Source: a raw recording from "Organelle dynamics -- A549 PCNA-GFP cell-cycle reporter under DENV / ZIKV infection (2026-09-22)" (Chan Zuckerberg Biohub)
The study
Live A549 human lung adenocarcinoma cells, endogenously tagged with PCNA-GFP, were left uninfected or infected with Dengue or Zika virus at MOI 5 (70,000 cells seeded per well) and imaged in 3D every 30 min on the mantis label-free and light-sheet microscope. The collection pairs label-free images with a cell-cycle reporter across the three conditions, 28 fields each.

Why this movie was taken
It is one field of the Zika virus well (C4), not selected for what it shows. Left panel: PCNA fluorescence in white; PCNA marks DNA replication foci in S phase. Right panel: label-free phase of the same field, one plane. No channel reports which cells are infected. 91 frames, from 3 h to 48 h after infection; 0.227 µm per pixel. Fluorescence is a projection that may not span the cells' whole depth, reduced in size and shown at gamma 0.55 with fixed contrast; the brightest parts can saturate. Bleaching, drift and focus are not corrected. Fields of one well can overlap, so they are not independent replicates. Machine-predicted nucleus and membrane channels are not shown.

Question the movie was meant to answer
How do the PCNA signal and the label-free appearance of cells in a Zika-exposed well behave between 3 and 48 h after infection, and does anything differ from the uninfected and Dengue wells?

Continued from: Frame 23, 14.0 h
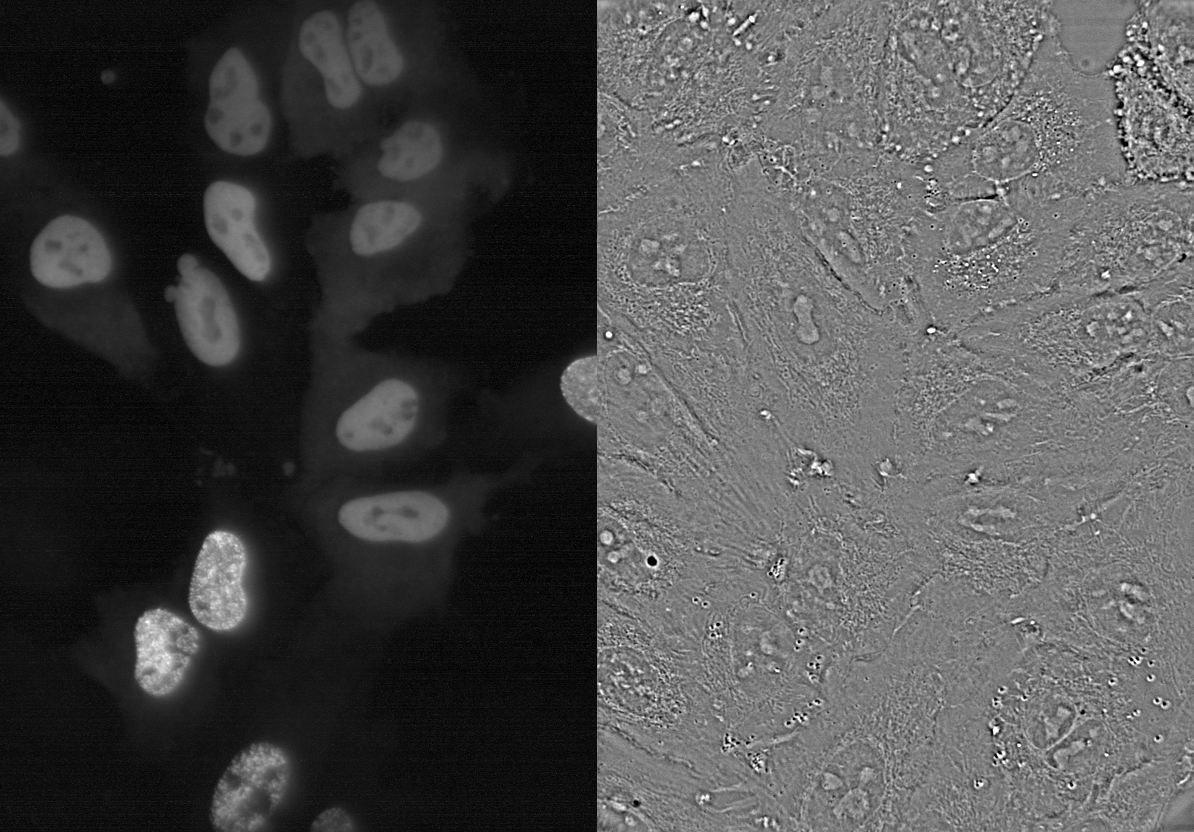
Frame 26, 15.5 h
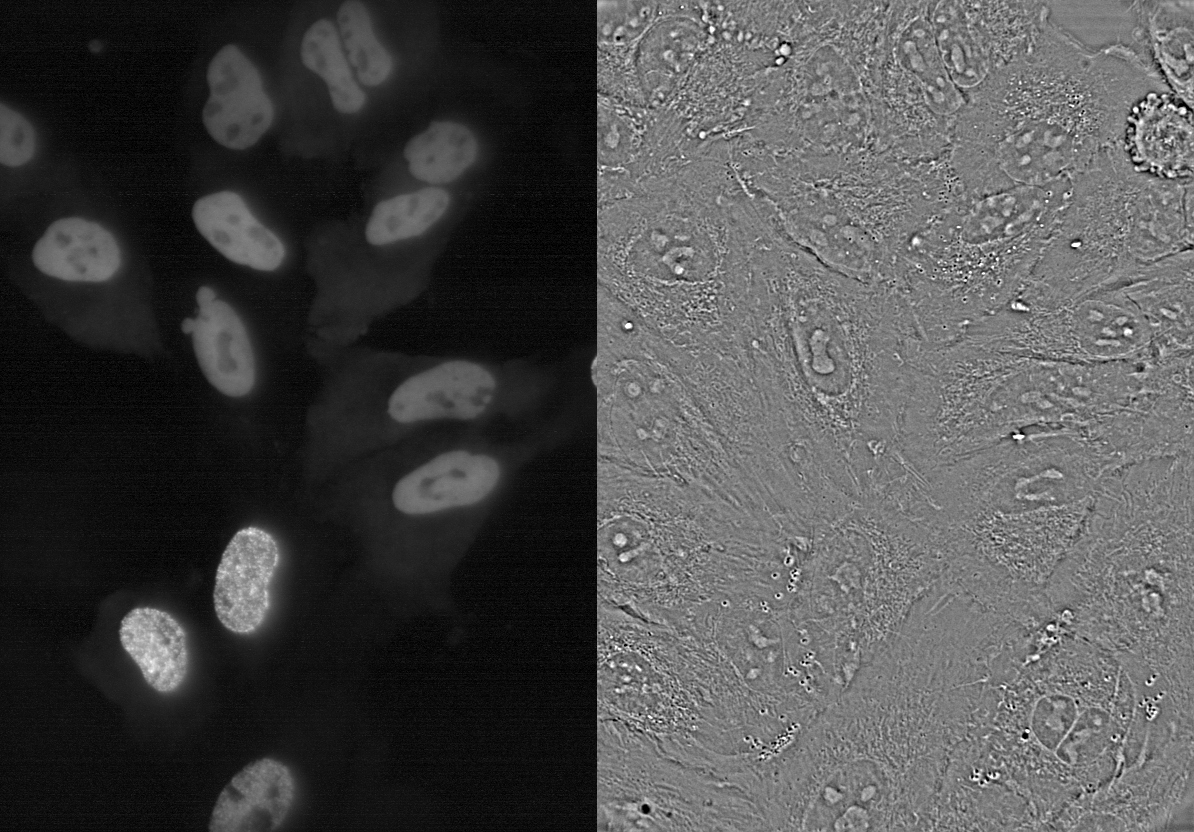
The population mostly advances within phases rather than crossing between them. Both members of the lower pair still carry abundant PCNA foci, so they remain in S phase, the upper one about 8.5 h after entry. It now has a few brighter spots and rim foci, but no clear switch to sparse, coarse late foci. The bottom-edge nucleus keeps replicating too, its foci less contrasted than at 14 h.

The kidney-shaped cell's daughters spread further and their nuclei fill out, while granules around the lower one become less crowded. That fits a temporary appearance after mitosis. The central daughters have smooth PCNA 6.5 h after division, consistent with continued G1. Between them and the left-edge nucleus, another smooth nucleus keeps small PCNA-containing buds at one pole, probably nuclear-envelope blebs or attached micronuclei, not evidence of infection by themselves.

A PCNA-poor cell beside the gap withdraws its edges and rounds by 15.5 h, with beaded blebs around it. Mitotic rounding and early death both remain possible.

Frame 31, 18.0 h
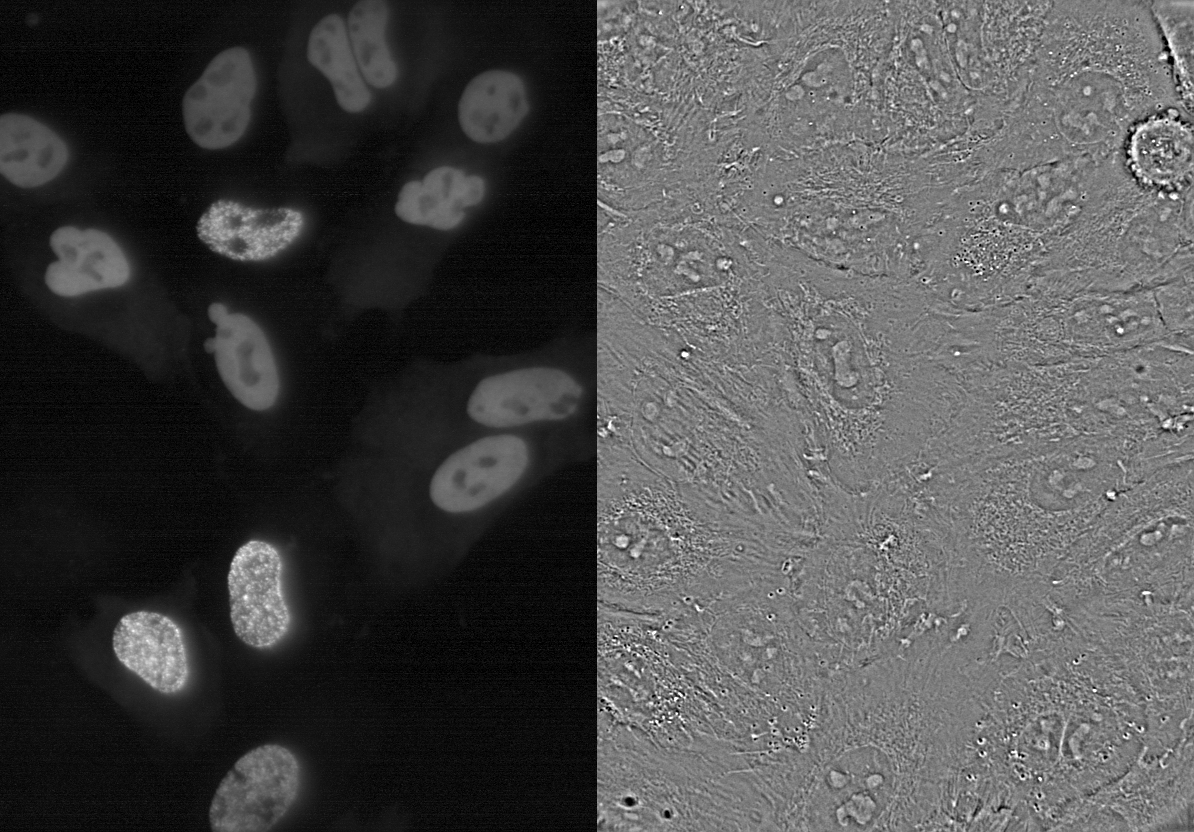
One more cell starts replicating DNA while other S-phase cells linger. The nucleus next to the budded one is smooth at 16 h, but half an hour later its PCNA is gathered in many bright foci around dark nucleoli, consistent with rapid clamp loading at S entry. It had no obvious cytoplasmic PCNA pool, so that pool does not reliably distinguish G1 from G2. The lower pair still shows many foci, the upper member about 11 h after entry. That is not yet unusual for these cells, because S phase takes about 13 to 16.5 h in the uninfected wells.

A low-PCNA cell near the right edge rounds up on retraction fibres at 16 h, with a central band that is probably its metaphase plate, and is flat by 16.5 h. The PCNA-poor cell beside the gap stays rounded for 2.5 h, favouring mitotic arrest or death over normal division.

Two smooth nuclei become deeply lobed, one by 18 h beside clustered granules. In other cell types Zika gathers actin, microtubules and intermediate filaments around the nucleus [PMC10766649], which could press on it, but ordinary cytoskeletal tension could do the same.

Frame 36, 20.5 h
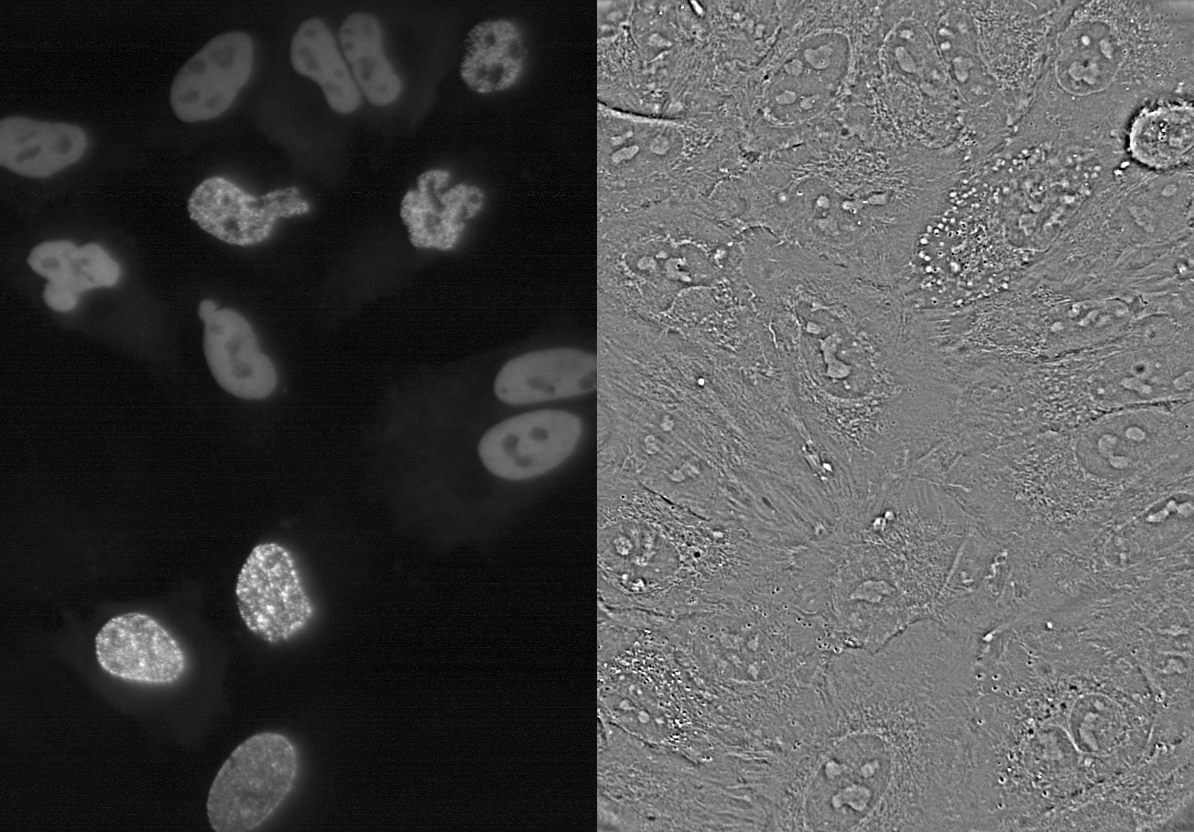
Two more nuclei enter S phase, and they are sisters, the daughters of the kidney-shaped cell that divided at 12.5 h, so their G1 lasted only about 6 to 6.5 h. The lobed one beside the clustered granules goes from smooth PCNA to many foci between 18 and 18.5 h, so its folded envelope does not prevent clamp loading at replication sites. Its sister, the smooth nucleus nearest the rounded cell, follows, with foci emerging around 19 h and clear by 19.5 h. The replicating nucleus beside the budded one draws out a narrow extension that also contains foci, perhaps through cytoskeletal pulling.

Both members of the lower pair develop brighter, coarser foci, which suggests they are progressing towards later S, about 13.5 and 10.5 h after entry, rather than being arrested. The bottom-edge nucleus keeps foci of low contrast, as in mid-S.

Granules in the lobed cell become larger and more refractile by 20.5 h, during S phase, so my post-mitotic explanation does not cover this cell; vacuoles, lipid droplets, stress or infection are possible. The PCNA-poor cell stays rounded after 5 h, further disfavouring normal mitosis.

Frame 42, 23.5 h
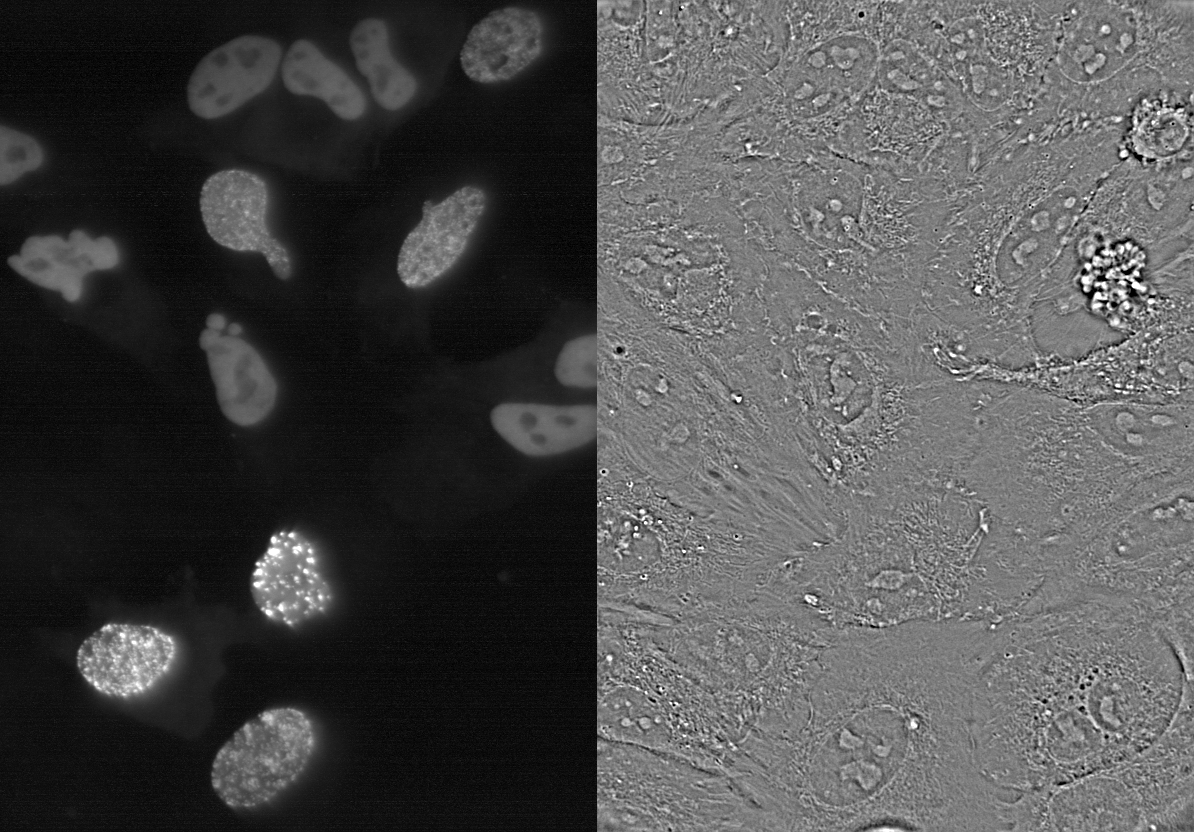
The upper member of the lower pair reaches unmistakable late S phase about 16.5 h after entry. Its foci coarsen gradually, then between 23 and 23.5 h become sparse and very bright over a diffuse PCNA pool. Its S phase is therefore at the slow end of the 13 to 16.5 h seen in uninfected wells, but is running to completion. Its partner retains dense foci. The bottom-edge nucleus now shows clearer, coarser foci, as it too moves towards late S.

The lobed replicating nucleus smooths into an elongated oval by about 22 h while its surrounding granules disperse. Both changes were therefore reversible, which fits cytoskeletal tension and transient stress better than a fixed virus-induced deformation, but does not exclude infection.

Next to it, a PCNA-poor cell collapses between 23 and 23.5 h into a tight cluster of blebs, exposing bare substrate. That speed and form suggest apoptosis; Zika is one possible cause. The cell rounded since 15.5 h remains so, now ringed with beads, making death likelier. The budded nucleus gains extra PCNA-containing buds, suggesting continuing envelope instability.

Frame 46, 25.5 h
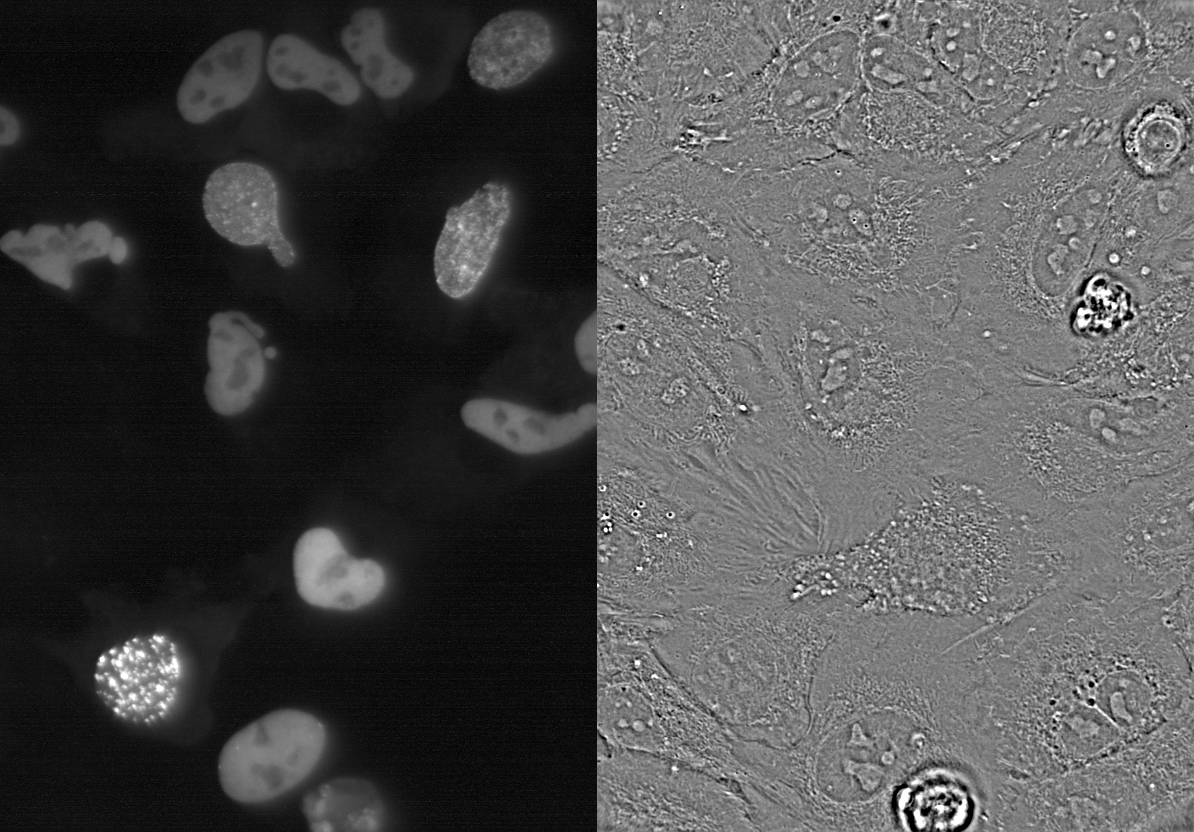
Two more cells finish replicating DNA, so neither S phase was an arrest. In the upper member of the lower pair, the bright late foci seen at 23.5 h are almost gone by 24 h, leaving smooth PCNA and a few rim specks, consistent with rapid clamp unloading about 17 h after S entry. The bottom-edge nucleus follows: sparse bright foci at 24.5 h give way to smooth PCNA by 25 h, roughly 11.5 h after entry. The pair's lower member advances to coarse, separate foci. The nucleus with the extension behaves differently: its fine foci dim, leaving a few bright spots over a diffuse pool, without the usual coarse, bright late stage.

The upper member keeps its PCNA nuclear at 25.5 h, but its cell contracts and becomes densely granular, obscuring the nucleus in phase; early mitotic rounding or stress could cause this. A rounded cell with dim PCNA enters at the bottom edge, its fate unclear.

The collapsed cell condenses into a compact refractile body while neighbours cover the bare substrate, further supporting death. The budded nucleus's largest bud flattens against its pole and appears rejoined, suggesting some buds remained connected.

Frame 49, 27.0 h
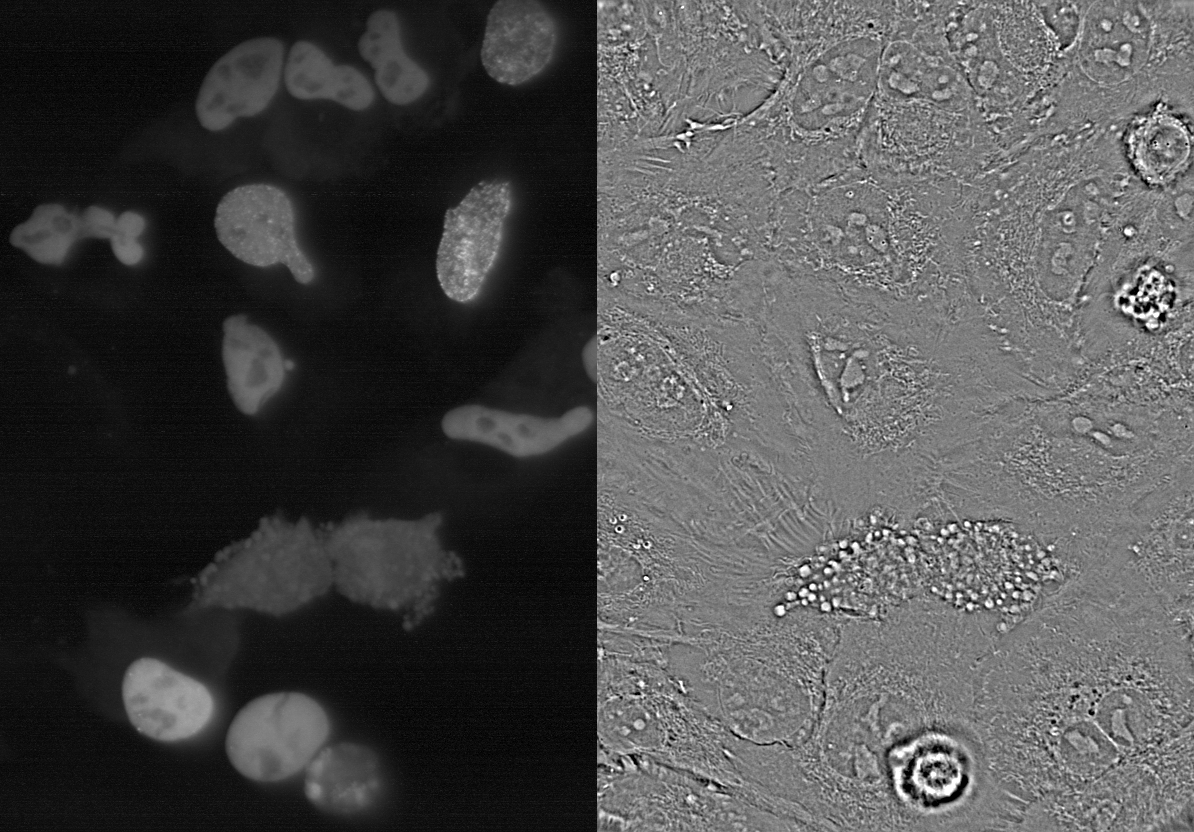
The upper member of the lower pair divides, so its contraction at 25.5 h was early mitotic rounding rather than stress. By 26 h its envelope has opened, and PCNA fills a rounded cell on retraction fibres except for a darker central band, probably the metaphase plate. Two blebbed daughters follow at 26.5 h and re-spread by 27 h, with PCNA not yet visibly concentrated in nuclei. Many of their refractile edge granules contain PCNA, so these are probably surface blebs filled with cytosol rather than droplets. Smooth PCNA lasted 1.5 to 2 h: a long S phase still led promptly to division.

Its partner finishes S phase: its foci thin out by 26.5 h and are nearly gone by 27 h, about 17 h after entry. The bottom-edge nucleus stays smooth and intact, as in G2.

The left-edge lobed nucleus constricts into lobes joined by narrow necks, perhaps under cytoskeletal tension. The dim cell at the bottom edge stays rounded with patchy PCNA and does not divide, making death likelier.

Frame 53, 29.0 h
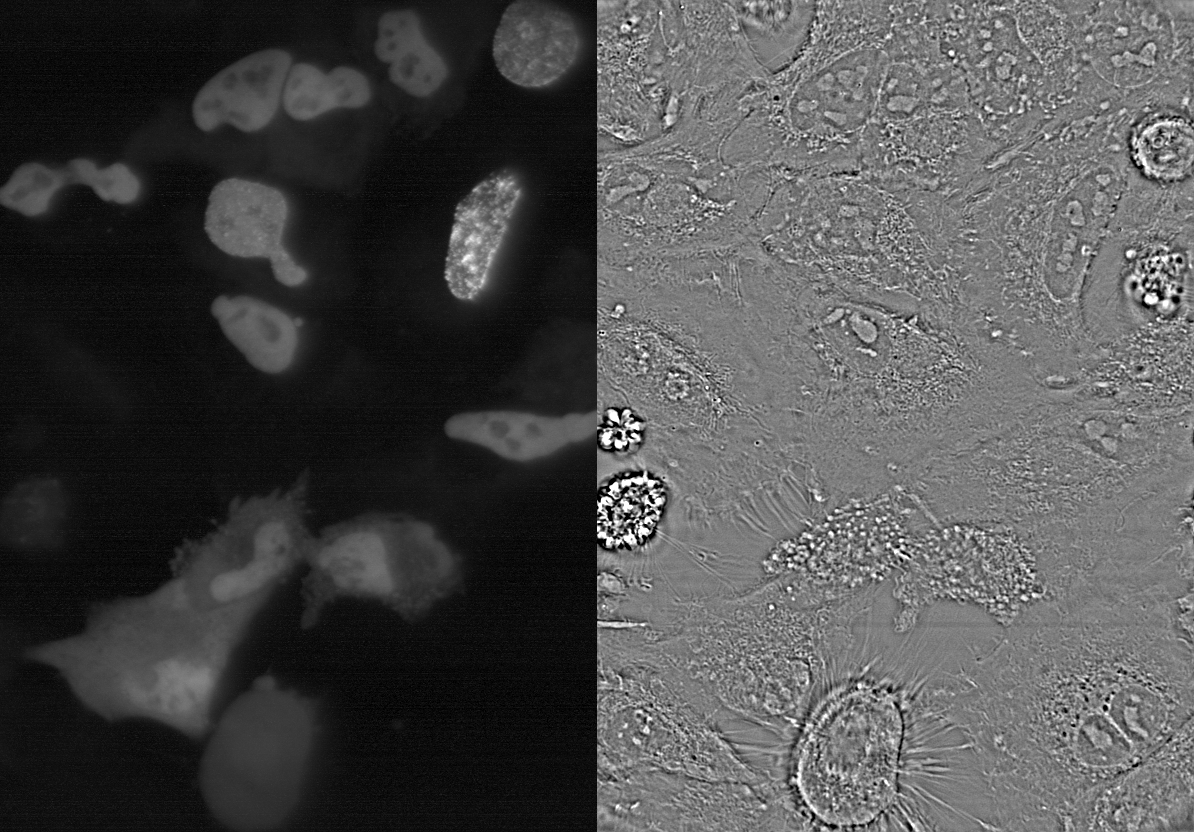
Two cells that recently finished S phase now proceed toward division. The bottom-edge nucleus keeps smooth PCNA until 28 h. By 28.5 h its envelope has opened and PCNA fills a still-broad cell, which by 29 h has rounded up on radiating retraction fibres. Its smooth phase lasted about 3.5 h, longer than the others but not an arrest. The lower pair's remaining member follows about half an hour behind: PCNA floods its flat cytoplasm while some lingers around the nucleus, probably envelope breakdown caught early, although interphase rupture is possible.

The first pair member's daughters re-import PCNA by 27.5 h and regain nucleolar gaps, and their blebs shrink; one nucleus then bends into a dumbbell. The elongated replicating nucleus develops brighter, coarser foci, consistent with later S.

The dim rounded body lay over the bottom-edge cell and is gone by 29 h, suggesting a loosely attached dead cell. Two rough, PCNA-poor bodies appear at the left edge, probably dying; a viral cause is unproven.

